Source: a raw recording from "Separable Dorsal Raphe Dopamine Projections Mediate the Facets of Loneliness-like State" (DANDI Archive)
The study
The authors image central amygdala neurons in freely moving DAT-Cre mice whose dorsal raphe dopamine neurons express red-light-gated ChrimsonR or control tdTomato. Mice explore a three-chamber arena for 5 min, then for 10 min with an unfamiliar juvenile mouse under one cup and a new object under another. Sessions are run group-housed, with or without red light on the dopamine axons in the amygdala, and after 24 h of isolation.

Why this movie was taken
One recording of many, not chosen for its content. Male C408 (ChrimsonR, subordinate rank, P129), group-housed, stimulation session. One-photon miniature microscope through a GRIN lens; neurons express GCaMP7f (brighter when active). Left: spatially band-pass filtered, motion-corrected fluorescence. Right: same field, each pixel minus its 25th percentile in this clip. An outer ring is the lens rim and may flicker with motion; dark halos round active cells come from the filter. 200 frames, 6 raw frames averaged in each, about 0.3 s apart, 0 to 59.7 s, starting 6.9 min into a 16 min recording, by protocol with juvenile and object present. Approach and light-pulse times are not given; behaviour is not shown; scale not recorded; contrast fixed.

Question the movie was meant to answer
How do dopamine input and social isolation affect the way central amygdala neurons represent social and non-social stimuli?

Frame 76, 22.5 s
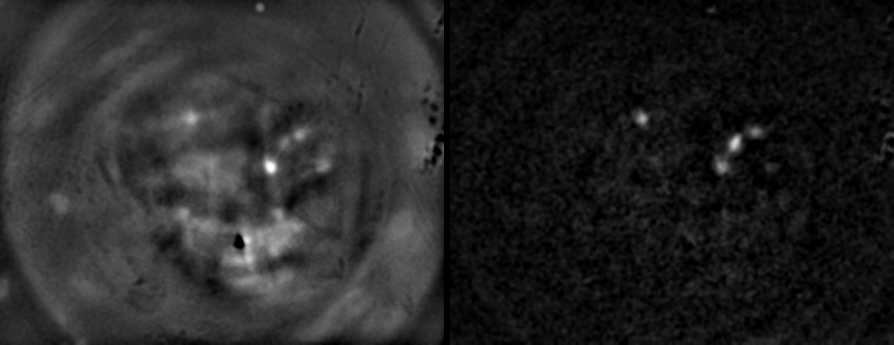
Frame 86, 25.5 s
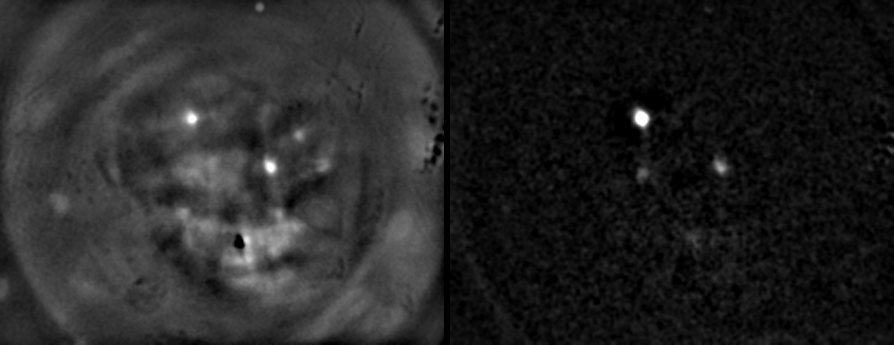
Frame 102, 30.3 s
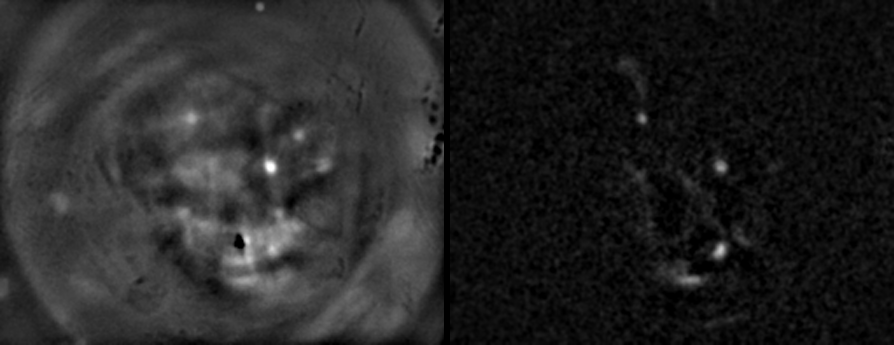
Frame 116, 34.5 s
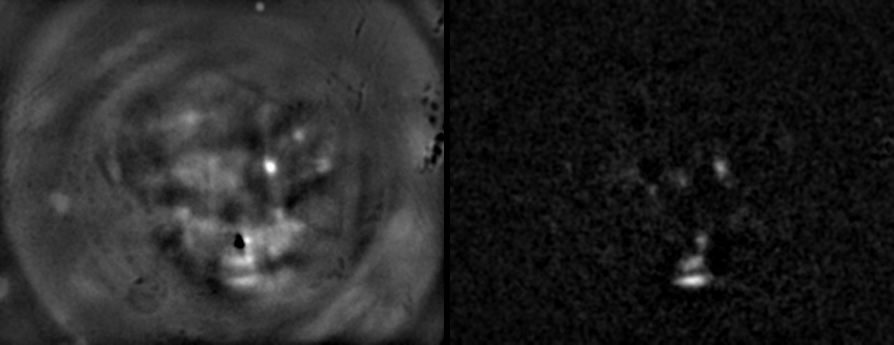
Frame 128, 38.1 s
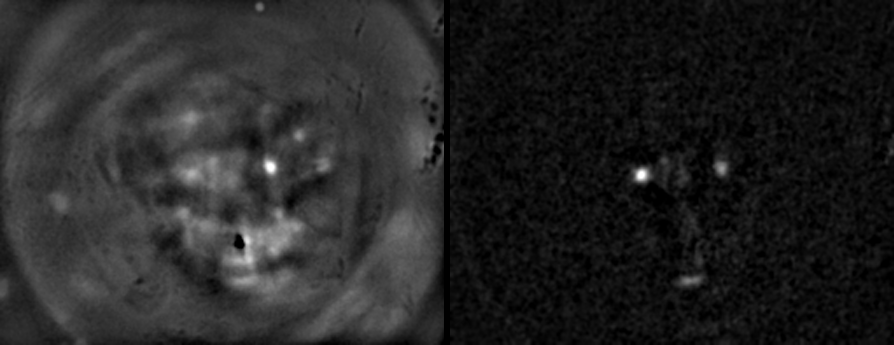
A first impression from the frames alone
Many fine processes light up across the field just before three neurons burst nearly together. Frames: at 30.3 s two long diagonal streaks, a hooked line above the upper soma (not described in the notes) and a broad wedge beside the flat patch are visible together; most are weaker at 30.6 s, as the neuron below the upper one brightens. The hook appears when the upper soma is nearly dark, and it was not seen during that soma's long plateau, so it is probably not a backpropagating signal of that cell. Inference: an input volley may have driven local dendritic calcium, or labelled axons, before somatic bursts at 30.9 s. A brief change of depth could also reveal several processes at once.

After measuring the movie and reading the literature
Glowing threads: partly an active cell's branches
Several thin lines really do glow for about a second in this amygdala recording, but two of them match branches that also light up when one already active neuron bursts at other times, and nothing shows that an incoming signal lit the field before the neurons fired.

At 30.3 s several thin structures glow together: a hook above the upper neuron, two diagonal streaks, a short branch beside the low neuron, and a wedge on a flat patch. They stand well above quiet parts of the field, without unusual lateral motion or rim flicker.

What could not be tested comes first. Raw 20 Hz frames, pulse times and behaviour were not available, so order within 0.3 s, and any cause, remain untested. Depth was not measurable.

The first reader proposed that an input volley lit these processes before the neurons burst. The timing does not support that. The low neuron, D, has already risen at frame 101, one frame before the streaks peak; only two other somata, B and E, rise later. The upper soma was fading, not dark. A similar cluster of onsets arises in 16% of shuffles.

Some lines return with D. Excluding this event, D has five other bursts. The side branch matches in 4 of 5 and the right streak clearly in 2 of 5; both averages exceed nearly all time-shifted controls (p = 0.006). The frames most like the right streak are all D bursts. The filtered panel without baseline subtraction gives the same result, so subtraction did not create it. The simplest reading, for one neuron in one movie, is that these two lines belong to D. Whether they are dendrites, axons or a co-active neighbour was not shown.

Other results limit this. Right-streak brightness alone does not follow D, partly because another soma overlaps its top end. The bursts were selected by eye, so the p values are optimistic. The hook's pattern is not tied to D (p = 0.13); its upper blob returns alone at frames 180-182, suggesting a separate element. The left streak matches no single D burst above threshold. In the two other bursts where both D-linked lines were clear, no B or E burst followed within 1.5 s. Across all five other onsets E never followed; B did once within 1.2 s and once at 1.5 s.

One loose end favours the volley: the right streak and hook are slightly raised a frame before D. It is one small event without a consistent repeat.

Five other movies gave no clean replicate; linear structures there partly follow rim flicker. The closest paper opened, on striatal interneurons under a microendoscope, already describes neuropil preceding somata and attributes it to the neurons' own backpropagating spikes. The source passages read do not discuss processes. This is ordinary soma-linked signal with unassigned remainders, of practical interest mainly for cell extraction.

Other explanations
1. Input volley (afferent or local dendritic) driving B and E. For: right streak and hook are weakly raised at frame 100, one 0.3 s frame before D. Against: in the 2 other bursts where both D-linked lines are clear (onsets 137, 176), B or E did not burst within 1.5 s. Over D's 5 other onsets E never followed, and B followed once within 1.2 s (after 49, +55 units at 0.9 s) and once at 1.5 s (after 156). The decisive test, onsets in raw 20 Hz frames aligned to pulses and behaviour, could not be run. About 8%.
2. Red-light trains. Methods give 8 pulses at 30 Hz every 1 s, too frequent to single out this moment; real pulse times are unknown. Under 5% as a specific trigger.
3. Motion or depth change. Lateral motion is ordinary; depth untested. About 4%.
4. Filter halos: dark surrounds beside D and the patch can sharpen or cut diffuse glow into streaks. Contributory; hard to exclude for the left streak.
5. Axons or another cell always co-active with D: not separable here. About 15% for the two D-linked lines.

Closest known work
PMC6338468 (opened, passages) is nearest: under a microendoscope in freely moving mice, striatal cholinergic neuropil rises up to about 2 s before somata; slice tests attributed dendritic calcium to backpropagating spikes, not to thalamic input. Same: one-photon, processes around somata, possible lead. Differs: cell type, averaged diffuse neuropil of 44 soma-annulus pairs. Left as new: only that branches near one central-amygdala neuron can be seen and matched across bursts, a technical detail.
PMC6974354 (opened, passages): strong soma-dendrite calcium coupling in cortical layer 5 by two-photon imaging.
PMC6664352 and PMC5871355: seen in search, not opened.
A search for central-amygdala dendritic calcium returned nothing on that region.

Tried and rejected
Against or uninformative: mean right-streak brightness does not track D over the clip (r = 0.07); of 14 frames at 85% or more of its frame-102 value only 2 (102, 177) have D clearly active. At 145-147 a bright soma near (233,180) overlaps that ROI, so pattern matching was used instead; the other high frames were not all explained. Left streak versus D: brightness p = 0.82, pattern p = 0.028 but 0 of 5 bursts above threshold. Hook brightness gave p = 0.011, but its pattern did not (p = 0.13). The earlier random-frame null ignored time structure and is replaced. Off-soma variance ranks frame 102 only 53rd of 200; elongated-structure count ranks it 9th, 3 structures. At frame 101 D, right streak and hook stand at 57-61% of their frame-102 rise, side branch and left streak at 42-47%: roughly, not exactly, together.
Processing: the filtered left panel, without percentile subtraction, gives the same answers (right streak 0.53, side branch 0.81, whole field 0.39, each p = 0.006), so subtraction did not make them. Six-frame averaging can make sequential events look simultaneous and hides order within 0.3 s; the band-pass filter cannot be undone; one minute of 16 was seen.

